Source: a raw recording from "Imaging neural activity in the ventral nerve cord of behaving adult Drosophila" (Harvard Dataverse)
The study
The authors open the dorsal thorax of adult flies to allow two-photon imaging of nerve cord neurons and of axons in the neck connective while the tethered fly moves its legs on an air-supported ball.

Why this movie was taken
It is one of many trials recorded to assess the functional properties of Moonwalker Ascending Neurons (MANs), which project from the nerve cord to the brain; earlier activation experiments implicated them in control of backward walking. An adult female expresses GCaMP6s (cyan, calcium) and tdTomato (red, activity-independent) in MANs; both together look white. Left: x-z cross-section of the neck connective, 0.104 µm/px horizontally, depth vertical (scale unknown). The line labels a dorsal and a ventral pair, but spots are not individually identified and may include other axons; the fly's left/right is unrecorded. Frames are smoothed means of 2 scans without added motion correction, so shared shifts or brightness changes suggest tissue motion. Right: simultaneous infrared side view, one snapshot per frame; yellow is a computed tint marking movement during that frame. Steps and walking direction are not resolved. 300 frames, 0.727 s apart, 0-217.3 s. No air puff was detected.

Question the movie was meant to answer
Does calcium in these axons change over the trial, and is any change related to what the fly is doing?

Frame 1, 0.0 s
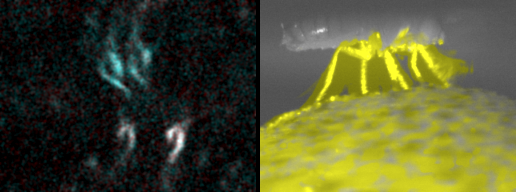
Moonwalker Ascending Neurons carry signals from the ventral nerve cord, where the leg motor circuits lie, up through the neck connective to the brain. Because driving them has implicated them in backward walking, they may tell the brain about, or help command, a particular walking state. Here their axons are cut in cross-section while the tethered fly is free to move its legs on the ball. Spikes arriving along an axon open voltage-gated calcium channels; GCaMP6s brightens as calcium binds and decays over a second or more, so it reports sustained or bursting activity rather than single steps. tdTomato ignores calcium and serves as the reference for tissue movement.

The fly is active as the trial opens: movement is marked along the legs and across much of the ball, though its walking direction cannot be known. Two hooked profiles, probably the deeper, ventral pair, carry both markers, one more strongly than its partner. The shallower cluster, probably including the dorsal pair, is dominated by GCaMP6s. That could mean raised calcium during movement, but low tdTomato expression or other labelled axons would look the same. A single frame gives no baseline; the test is whether GCaMP6s falls relative to tdTomato when the legs stop.

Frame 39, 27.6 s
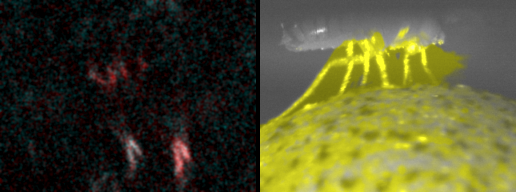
Calcium falls in the dorsal axons within a few seconds while the legs keep moving. GCaMP6s drops from the first moments, is level with tdTomato by about 3 s and clearly below it by 5–6 s, and it stays low to 27.6 s. Spiking had probably slowed or stopped, letting calcium be cleared and the sensor decay over seconds. tdTomato persists in the same profiles, so the initial GCaMP6s excess more likely reflected raised calcium than the low tdTomato expression I suggested.

The ventral axons decline later and not together. The weaker profile keeps a GCaMP6s excess until about 14 s, with a renewed rise at 11–12 s when the dorsal pair is already low. Its partner is then low, but returns to a balanced signal at 15–16 s before fading. Both profiles bend and split together, which is neck tissue moving during scans, not axons changing shape; their opposite calcium changes are not explained by that.

Legs and ball move almost without a break, so leg movement alone does not sustain dorsal calcium. The opening signal may belong to a particular action or to trial onset; the side view cannot tell which.

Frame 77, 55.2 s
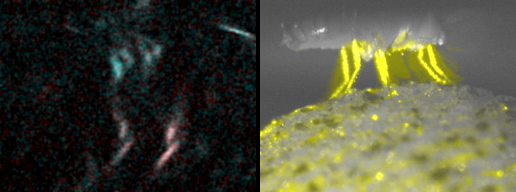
The dorsal axons stay quiet through walking, standing and foreleg movement, then regain calcium in a single late rise. tdTomato dominates them from 27.6 to 53.8 s, apart from near-equal signals at 30–31 s after a one-frame stop. GCaMP6s climbs from 54.5 s and exceeds tdTomato in both profiles by 55.2 s, more strongly in one, as expected if both members of the dorsal pair fired. tdTomato is still present in both, so different axons entering the plane is an unlikely explanation. A second episode weakens my trial-onset explanation.

The fly stops walking at about 38–40 s and again at 42–44 s, when what are probably its forelegs work in the air above a still ball; dorsal calcium is low throughout. Neither stopping nor foreleg movement is therefore enough. The late rise comes as vigorous walking gives way to partial ball movement, with the legs drawn in beneath the body but still moving. One coincidence cannot show which leg action matters.

The ventral axons follow walking more closely. The more strongly labelled one sinks to its lowest level while the fly stands, then recovers after walking resumes at 45.8 s until its markers are balanced at 53–54 s, before the dorsal rise. Its partner lags and recovers less at first.

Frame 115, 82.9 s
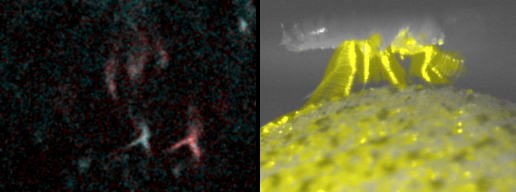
The dorsal axons sustain high calcium, lose it, regain it and fall back. GCaMP6s strengthens in both profiles to a peak at 61–64 s, drops below tdTomato by 70–71 s, surges again between 71.9 and 73.4 s, and gives way to tdTomato by 80.7 s. The paired changes suggest shared bursts of spiking, with calcium cleared in between. tdTomato remains visible dorsally during the dip, so tissue movement alone does not explain it.

The ventral pair follows a different course. Its GCaMP6s builds by 62–65 s, persists to about 70 s while the dorsal signal collapses, and shows no surge to match the dorsal one at 73.4 s; both ventral axons are low by 78.5 s, and the weaker recovers partly by 82.9 s. The pairs probably receive partly separate drive.

Both dorsal rises come as ball movement breaks up: the first peaks as the ball stops at 61.0 s, with the hindlegs braced back, and the second begins when the ball nearly stops at 72.7 s. Calcium then fades through a stop at 77–78 s and through steady movement after it. In other flies moonwalker ascending neurons respond to pushing on the ball and backward walking, and more weakly to forward walking [PMC10076225]. Pushing would fit such broken movement, but this view cannot confirm it.

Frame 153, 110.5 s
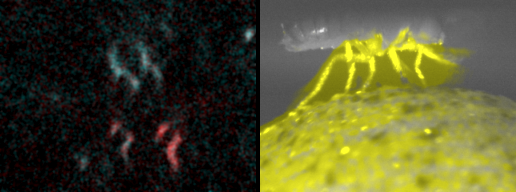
The dorsal axons have two bouts of raised calcium, each starting as the legs move and decaying once the fly stops walking. GCaMP6s jumps above tdTomato in both profiles at 83.6 s, during partial ball movement, and holds to 85.8 s. It then fades while the fly stands on a still ball working what are probably its forelegs, and tdTomato leads by 88.7 s. Decay over 2–3 s is what clearance after spiking stops would look like. A slight rise at 90.8 s, as walking resumes, does not last through the continuous walking that follows.

The second bout is larger. It starts at about 100 s as ball movement becomes intermittent, peaks at 104–106 s, and declines smoothly from 106.8 to 109.7 s while the fly stands. Spiking therefore probably accompanies broken, start-and-stop leg movement; pauses and foreleg rubbing are when calcium is lost. The view cannot show whether the fly is pushing on the ball or stepping.

The ventral pair is again partly independent. Both axons are lowest at the end of the stand, at 89 s, and regain GCaMP6s by 92 s as the fly walks and the dorsal signal falls. They also rise modestly at 104–106 s, well below the dorsal surge.

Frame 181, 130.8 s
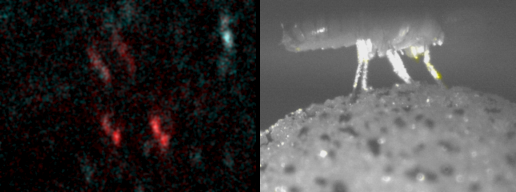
The dorsal axons clear their calcium and settle at a low level that the next bout of walking hardly lifts. GCaMP6s is level with tdTomato by 112.6 s, tdTomato dominates by 116 s, and the low state holds to 130.8 s, as expected if spiking has largely stopped. From 117 to 120.6 s the legs and ball are almost motionless and the profiles compact, giving a cleaner resting reference than before. Legs and ball move broadly from 121.4 to 125.0 s, yet dorsal GCaMP6s stays below tdTomato. Foreleg movement at 114–116 and 126–129 s does not raise it either.

The weaker ventral axon has an abrupt event of its own. At 125.0 s tdTomato leads in it; by 125.7 s, as the ball comes to rest and the forelegs start to move, GCaMP6s is several times stronger and exceeds tdTomato. It fades over about a second and brightens briefly again at 127.9 s. Its partner and both dorsal axons stay tdTomato-dominated, and its own tdTomato remains, so this is neither general brightening nor loss of the axon from the plane. A burst of spiking in one axon is likely, perhaps from one side of the nerve cord. Before this event both ventral axons had sunk to very low calcium while the fly stood still.

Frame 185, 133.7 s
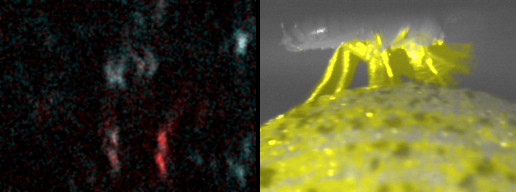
The dorsal axons fire again, modestly, as the fly goes from standing to vigorous leg movement. At 130.8 s the fly is almost still, having been off walking for about 5 s, and tdTomato dominates both dorsal profiles. The legs begin to move at 131.5 s and then spread as the ball turns, yet dorsal GCaMP6s is still low at 132.3 s. By 133.0 s it exceeds tdTomato in both profiles together, as expected from shared spiking. The lag of roughly a second could be the sensor's rise time or drive that arrives after movement begins, so the order does not show whether these axons command the action or report it.

At 133.7 s the dorsal profiles are distorted and both markers are fainter, so tissue movement may obscure the peak. The weaker ventral axon gains some GCaMP6s, while its partner stays dominated by tdTomato, arguing against a uniform brightness change.

The rise comes while ball movement is still partial. Since the bout around 124.3 s raised little calcium, the kind or vigour of movement probably matters.

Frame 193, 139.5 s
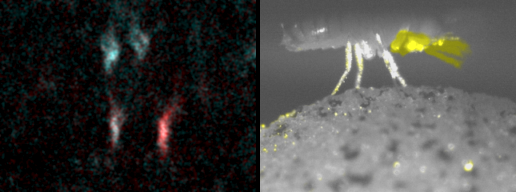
The dorsal axons let calcium fall during sustained leg movement, then raise it again as this bout breaks up. GCaMP6s recedes from 134.4 s and trails tdTomato in both profiles by 136.6 s, while the legs keep sweeping. It recovers from 137.4 s, when ball movement has dropped to about half, and is moderately raised in both at 139.5 s, when the fly stands with only its forelegs (probably) moving off the ball. The neck is steadier now, so the contrast with the tdTomato-dominated still state at 130.8 s is probably real calcium.

Because the rise begins during movement, the signal at the first moment of standing is best read as calcium outlasting the end of the bout, as it did after 85 and 106 s, rather than as a response to the pause or to foreleg rubbing. Falling during steady movement and rising as it becomes uneven is the same pattern as in the earlier bouts.

Both ventral axons gain GCaMP6s from about 135.9 s, while the dorsal signal is falling, and the weaker one keeps relatively more. That again suggests partly separate drive, though the doubled profiles during movement make the exact timing uncertain.

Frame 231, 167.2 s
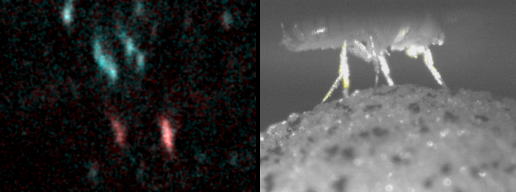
The dorsal axons clear the calcium from their last bout while the forelegs keep working, stay quiet through a long stand, then fire strongly as the hindlegs act. tdTomato dominates both dorsal profiles from about 142 s although the probable forelegs still sweep in the air, and the low state holds to 154.1 s. Foreleg movement alone does not sustain this activity.

Walking-like movement from 154.8 to 157.0 s raises dorsal GCaMP6s only slightly. It surges at 158.4–159.9 s, when both hindlegs are thrust back together, knees high, while the ball barely turns. It stays high to 162 s, dips as a hindleg sweeps backward off the ball at 162.8 s, and peaks again at 165.0 s after a short bout of movement. It then decays with the fly nearly still, but is still raised at 167.2 s. Shared spiking tied to hindleg pushing or rubbing is plausible. tdTomato persists in both profiles throughout the surge, so a tissue shift does not account for it.

Both ventral axons are at their lowest through the long stand. They gain GCaMP6s within about 1.5 s of the legs moving at 154.8 s, before the dorsal surge, and are lower by 161–163 s. Their calcium seems to follow walking, again suggesting partly separate drive.

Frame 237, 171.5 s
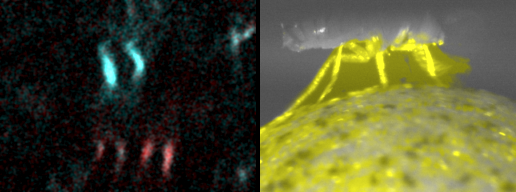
The dorsal axons clear the calcium from their last bout while the fly stands, then fire strongly as it breaks into vigorous leg movement. GCaMP6s fades in both profiles by 169.3 s, when the two markers are nearly matched. That supports my suggestion that the 167.2 s signal was calcium outlasting an earlier action. Small movements at the probable foreleg end at 167.9 and 168.6 s do not halt the decline.

Legs and ball are moving by 170.1 s, yet dorsal GCaMP6s is still weak; it rises at 170.8 s and is intense in both profiles by 171.5 s. This repeats the stand-to-movement onset at 133.0 s with a similar short lag, but is much larger. Shared spiking at the start of some vigorous bouts is likely, but sensor rise time leaves command and feedback unresolved.

The ventral pair stays dominated by tdTomato throughout, apart from slight GCaMP6s in the weaker axon at the end, so the dorsal surge is not general brightening. Movement doubles the profiles, but both dorsal axons keep their tdTomato at the peak, so loss of the imaged axons from the plane is not the explanation.

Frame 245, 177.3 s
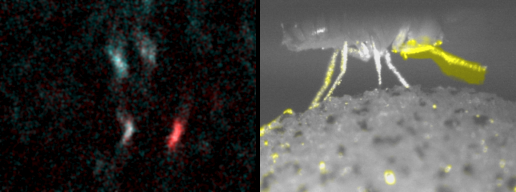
The dorsal axons hold high calcium through the rest of this bout and a brief stop, then clear it as the fly turns to moving what are probably its forelegs off the ball. GCaMP6s stays strong in both profiles from 171.5 to 174.4 s. At 174.4 s the fly is almost still, with the hindlegs braced back, the ventral profiles are single and dorsal tdTomato is present as before, so neck movement did not create the signal. Movement returns briefly at 175.1 s without restoring the peak. By 177.3 s GCaMP6s has faded in both, consistent with reduced spiking and calcium clearance over 2–3 s. The fall during foreleg movement again argues that rubbing alone does not drive these axons.

The weaker ventral axon gains GCaMP6s from about 173 s, after the dorsal rise, and keeps a nearly balanced signal at 177.3 s. Its partner remains dominated by tdTomato, so drive to the ventral axons may be unequal, though differing expression could also contribute.

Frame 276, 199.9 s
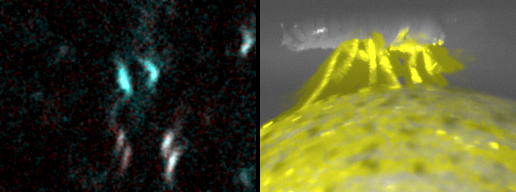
The dorsal axons finish losing their calcium, then regain it and top it up through a run of short bouts. GCaMP6s falls just below tdTomato at 179.5 s as the fly leaves its foreleg movement, and is strong again in both profiles by 181.0 s as legs and ball move. During each brief stand, at 188–189 and 192.6–194 s, it declines over the next second or two; each new movement, around 191 and from 195 s, brings it back. The raised signal while standing is therefore probably calcium left from the bout just ended, not a separate resting state, whereas at 130.8 s the fly had been off walking for several seconds. Repeated shared bursts would explain the long plateau, which is high again at 198–199 s. tdTomato stays in both profiles, so lasting displacement is unlikely.

The weaker ventral axon carries a GCaMP6s excess from 183 to 187 s, then loses it. At 197.0–197.7 s its more strongly labelled partner, tdTomato-dominated until then, brightens abruptly to a balanced signal and keeps it to 199.9 s, while the weaker one stays low. A one-sided change weakens fixed expression as the explanation and suggests unequal drive to the two axons.

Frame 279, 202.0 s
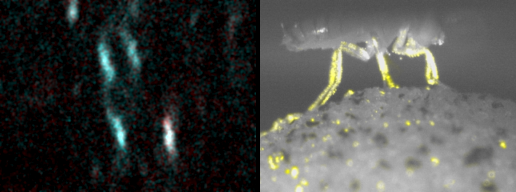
The weaker ventral axon gains calcium abruptly, about 3 s after its partner did. tdTomato still leads in it at 199.9 s, but by 200.6 s its GCaMP6s has roughly doubled and exceeds tdTomato. That excess is strongest at 202.0 s, with the fly almost still and the profiles single; at 201.3 s neck movement splits both ventral profiles and blurs it. The partner simply keeps the balanced signal it already had, so the change is not general brightening. A burst of spiking in one axon is likely, perhaps from drive to one side of the nerve cord, like the event at 125.7 s. Its tdTomato hardly changes, so a local shift onto another labelled axon is unlikely. With both ventral axons now raised, the two may be taking part in the same episode with a delay.

The dorsal axons dim together after 199.9 s but remain dominated by GCaMP6s as the fly slows, moves again and stands; the dip may partly be tissue movement.

The reversal I noted at 199.9 s was brief: the weaker axon again shows the higher GCaMP6s relative to tdTomato.

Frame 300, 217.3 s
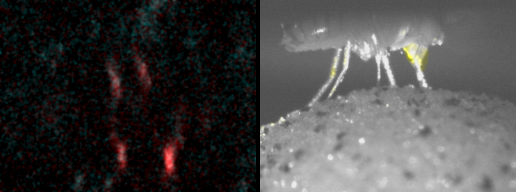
The axons give up their raised calcium in stages, and all four end the trial in a low state. Dorsal GCaMP6s decays as the fly stands, meeting tdTomato by 205.7 s, and vigorous leg and ball movement at 207.1 s does not at once restore it. It recovers in both dorsal profiles to a modest peak at 210.8 s, just after that movement ends, and a short movement at 212.2 s keeps it partly raised. It then fades as the fly stops; tdTomato leads by 217.3 s. Spiking has probably fallen, ending the run of dorsal bursts.

The weaker ventral axon behaves differently. Its GCaMP6s excess hardly declines from 202 to 206 s, while the fly stands and the dorsal pair loses all of its own, and it is still present at 209.3 s, about 9 s after its abrupt rise. Continued or repeated spiking fits this better than one brief burst. It loses that excess by 212.2 s, before the dorsal pair, while its partner has already declined by 204.9 s. This again suggests partly separate drive.

Only small movements, probably of the forelegs, continue over the last few seconds. tdTomato is steady in the dorsal and ventral profiles as GCaMP6s falls, so the low final state is probably real calcium.

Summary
Moonwalker Ascending Neurons carry nerve cord signals to the brain. Spiking lets calcium into their axons, raising GCaMP6s relative to tdTomato; the ratio falls over 2–3 s as calcium is cleared.

The probable dorsal pair switched repeatedly and together. Calcium was high at 0 s, low from about 5 to 54 s, and raised at 55–68, 72–78, 84–87 and 100–110 s. It was low from about 115 to 132 s, rose modestly at 133 and 138–140 s, and was low again from 142 to 157 s. It surged at 158–168 and 170–177 s, stayed high in repeated bursts from 181 to about 204 s, recovered partly at 209–214 s, and was low at 217.3 s.

The ventral pair changed on a different schedule, tending to gain calcium during walking and lose it in long stands. The more weakly labelled axon usually kept relatively more GCaMP6s and had episodes of its own at 125.7 s and from 200.6 to about 211 s. Spiking itself is inferred.

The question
Calcium changes. GCaMP6s rises and falls several-fold in the dorsal axons while their tdTomato stays nearly constant, including when the fly stands and the profiles are compact, so tissue shifts do not account for it.

It is related to behaviour, but not simply. Dorsal calcium is highest when ball movement is broken or partial, and lower both in long continuous movement (5–37 s) and in standing. Stands with high calcium (192.6 s) come just after a bout; after 5 s without ball movement it was low every time (130.8, 143–154 s). Foreleg movement does not sustain it. Recordings from other flies link these neurons to pushing on the ball and backward walking, and more weakly to forward walking [PMC10076225]. Pushing would fit, but neither it nor backward walking can be resolved here.

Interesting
1. The two dorsal axons rise and fall almost as one, but on a different schedule from the ventral pair, suggesting shared bilateral drive to one pair and partly separate drive to the other. I am confident of dorsal coactivity, moderately so of the independence. Recordings from identified axons, cross-correlated over many trials, would test it.

2. Dorsal surges accompany broken movement, often with the hindlegs braced or thrust back (61, 72.7, 158.4–159.9, 174.4 s). They may signal pushing or another hindleg action; the same posture at 112.6 s without raised calcium argues against posture alone. Confidence is moderate to low. Multi-camera leg tracking with measured ball force and rotation would help; silencing leg sensory neurons would test whether feedback is needed.

3. Single ventral axons gain calcium abruptly while the other does not (125.7, 197.7 and 200.6 s), possibly a one-sided leg or turning signal. tdTomato held steady, so a shift onto another axon is unlikely, but three events are few; confidence is moderate. Single-cell labelling, with ball rotation and legs tracked on both sides, would show whether such events recur with turning or particular leg actions.

